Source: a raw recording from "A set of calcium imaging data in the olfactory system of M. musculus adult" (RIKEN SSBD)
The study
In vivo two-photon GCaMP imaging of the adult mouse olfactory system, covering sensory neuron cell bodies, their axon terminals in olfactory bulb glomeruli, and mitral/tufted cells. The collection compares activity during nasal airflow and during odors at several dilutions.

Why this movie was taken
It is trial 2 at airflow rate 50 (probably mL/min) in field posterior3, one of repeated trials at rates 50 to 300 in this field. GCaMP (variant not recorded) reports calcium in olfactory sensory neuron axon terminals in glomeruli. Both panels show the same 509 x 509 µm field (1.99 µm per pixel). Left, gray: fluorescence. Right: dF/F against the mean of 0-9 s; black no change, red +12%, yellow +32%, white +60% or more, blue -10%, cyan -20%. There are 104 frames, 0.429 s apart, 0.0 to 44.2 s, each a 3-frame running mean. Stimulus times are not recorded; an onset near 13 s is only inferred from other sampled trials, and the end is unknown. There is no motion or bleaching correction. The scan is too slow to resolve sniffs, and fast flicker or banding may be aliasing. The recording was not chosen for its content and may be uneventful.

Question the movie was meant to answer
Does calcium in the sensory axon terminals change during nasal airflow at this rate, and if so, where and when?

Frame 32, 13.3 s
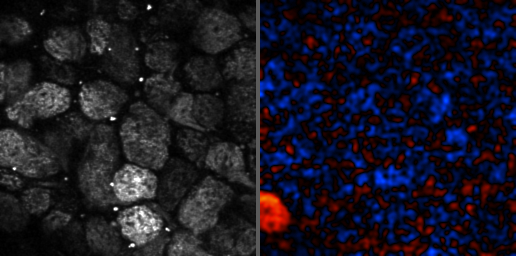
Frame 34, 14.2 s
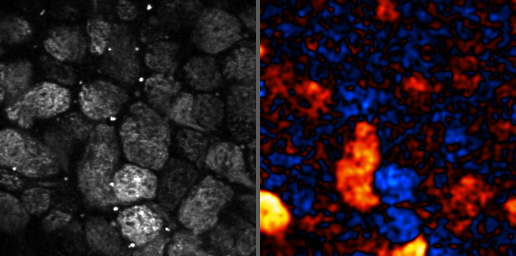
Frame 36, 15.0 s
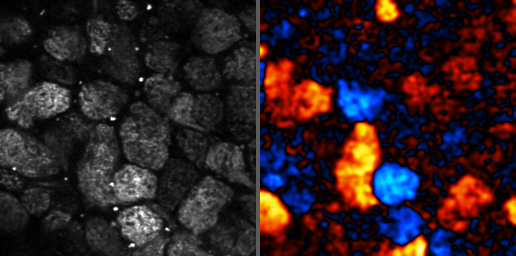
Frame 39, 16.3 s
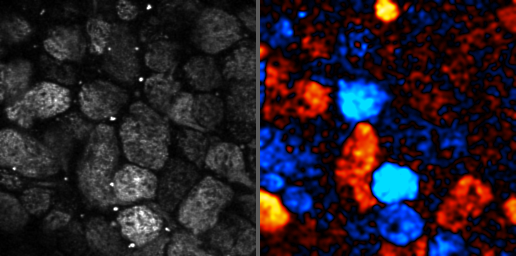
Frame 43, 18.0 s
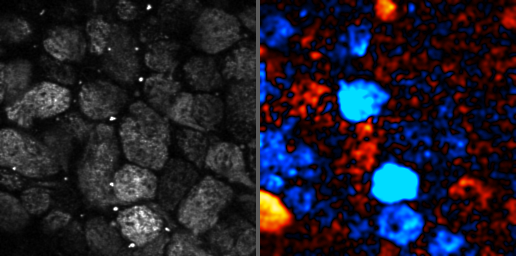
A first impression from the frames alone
Airflow silences two strongly labelled glomeruli for over 10 s without any preceding rise. Seen: both glomeruli lose signal within sharp borders from about 13.3-15.0 s. By notes and raw fluorescence they fall to about -30% and -26%, hold until about 24 s, then recover. Neighbours rise at the same time, and the lower bright glomerulus dips less. Known: sensory neurons can fire tonically, odorants can suppress them in vivo, and their terminals carry GABA-B receptors. Inference: these receptor types probably had tonic calcium that nasal flow removes, so airflow without added odor would be a two-signed input. The upper bright glomerulus begins to fall about when the first rise starts, and loss deepens as the elongated glomerulus fades, so neighbour-driven lateral inhibition is a poor fit. A suppressive trace odorant, or dilution of an ambient activating odorant by the stream, remains open.

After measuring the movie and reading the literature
Airflow repeatedly dims a few smell-input glomeruli
When air is passed through the mouse nose, two of the bulb's smell-input units lose about a third of their calcium signal for roughly ten seconds (four others lose less) and largely recover, in all six trials examined of one field, while other units brighten; why they dim is untested.

Axons carrying one receptor type converge on one glomerulus, so a confined signal change reports one class of sensory neuron. The cause of the change described here is untested: no receptor block, epithelial imaging, air-purity control or no-airflow trial is available.

What is seen is solid. In the main movie the upper bright glomerulus loses 33% and the one above the elongated glomerulus 35%, through to about 24 s, with recovery by about 33 s. Both dim in 6 of 6 trials. Across the field, 6 of 28 sampled sites dim by more than 8% in all six trials; the same test between pre-airflow windows gives 0 of 28. Slow shared drift can produce such falls in single trials before correction, so the six-trial count matters. Borders are sharp in the main movie, internal texture is largely kept, and there is no drift to account for it. Texture weakens somewhat in the second glomerulus in two trials. A running mean of three frames blurs timing but cannot make a ten-second loss.

Four corrections to the first reader. The dimming is not limited to two glomeruli. It does not start with the first rise: it lags the earliest excited sites by about 0.5-2 s. The second glomerulus rises first by 5-7% at rate 300. And 'silences' overstates a loss of one third, with incomplete recovery in some trials.

The flow series cuts both ways. The upper bright glomerulus loses 34-39% at every rate although summed excitation in the field grows 6-17-fold, and the second loses less as flow rises. Graded inhibition from visible neighbours predicts neither. But three of the six sites roughly double their loss as flow rises, as such inhibition would predict, and the lag also permits it. Saturated presynaptic inhibition would fit the flat case.

I weigh reduced tonic drive of particular receptor types at about 45% and presynaptic inhibition at about 38%. Tonic, glomerulus-specific basal activity is documented (PMC13116878), so there is something to lose. Mechanical, thermal, drying and chemical causes cannot be told apart.

The nearest opened paper, PMC6597857, reports inhalation-linked suppression in 3 of 72 sensory-terminal glomeruli. Odour-driven inhibition in such glomeruli is also known (PMC7335155). The probable source, Iwata et al. 2017, named from memory, could not be read; 'Fig1D' suggests the series is plotted there. What remains new, within one field and presumably one animal, is a sustained airflow-locked loss whose dependence on flow rate differs between glomeruli.

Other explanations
1) Presynaptic inhibition of terminals (GABA-B/D2; periglomerular or centrifugal): about 38%. For: suppression lags the first rise by about 0.5-2 s; 3 of 6 sites deepen as excitation grows; terminals are known targets. Against: A flat, B weakens; A stays low after the elongated neighbour's transient fades at rate 50; PMC7335155 says GABA-B reduction of OSN responses is largely intraglomerular. Saturation and unseen drivers are not excluded.
2) Within the peripheral account, chemical versus mechanical/thermal cannot be separated. PMC13116878 finds a small ambient-odour contribution to the basal map, which weighs somewhat against washout.
3) After-depression following brief unresolved excitation: about 5%; A shows at most +2% (12.5-16 s) in the trials printed; possible for B at rate 300, where a rise comes first.
4) Motion, focus, bleaching or display: about 3%. Texture falls somewhat in B in two trials, but neighbours do not share the loss and it reverses.
5) Vascular, pH or flavin effects: about 9%. Against: sharp borders while most adjacent glomeruli are unchanged or brighter; but the adjacent lower bright glomerulus also dims, and this was not directly tested.

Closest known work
Nearest: PMC6597857 (opened). GCaMP6f in OSN terminals, anaesthetised mice, artificial inhalation: after the clean-air result (1/72 glomeruli excited) it reports inhalation-linked suppressive responses in 3/72, and shows one in an odorant map. Same: sign and compartment. Differs: single inhalations, no flow-rate series in the passages read; whether 3/72 refers to clean air or odorant is not fully explicit. Left as new: sustained loss through an airflow epoch in 6 of 28 sites, with differing rate-dependence.
PMC13116878 (opened): basal glomerular map driven partly by endogenous and airflow-evoked OSN firing; no airflow-evoked loss in passages read.
PMC7335155 (opened): inhibitory odour responses in OSN glomeruli, more easily detected than in cell bodies.
PMC12506969 (opened): airflow discrimination and bulb inhibition; no terminal suppression in passages seen.
PMC5676773 (opened): fly odours reduce constitutive receptor activity; analogue only.
PMC9352350, PMC7073388, PMC4585128, all opened: nothing on airflow suppression of terminals in passages read.
Not in the open collection: PMC6596515, PMC7443284, PMC4299213. Inagaki 2020 (cited) not read; its title reports widespread inhibition in mouse OSNs in vivo.

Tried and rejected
Drift, duplicates, saturation, focus via texture, specks and radial halo: none explains the loss. Raw pre-stimulus drift alone can mimic >8% falls in single trials (9 and 13 of 28 sites), but not after median correction and never in all six.
Processing: no projection; a single plane with a 3-frame running mean, which blurs timing by about 0.4 s and could hide a very brief excitation but cannot create a 10 s loss. ROI averaging pools many axons. Gamma, black level and clipping can change percentages, not the confined absolute fall. dF/F colour was not used for numbers.
'Only bright glomeruli dim': a trend exists (rho F0 vs change -0.36 to -0.62) but a bright site (x54,y98) gives +14 to -5%, and dimmer sites do dim. Black-level clipping could contribute.
Suppression at two further sites is rate-limited: (x100,y44) -12 to -22% at 50-100 but about +2% at 200-300; (x164,y84) -10 to -14% falling to about 0. Map correlation with the main movie falls from 0.96/0.90 to 0.68, 0.30, 0.22 at rates 100-300. The dark background ROI was too noisy to use.

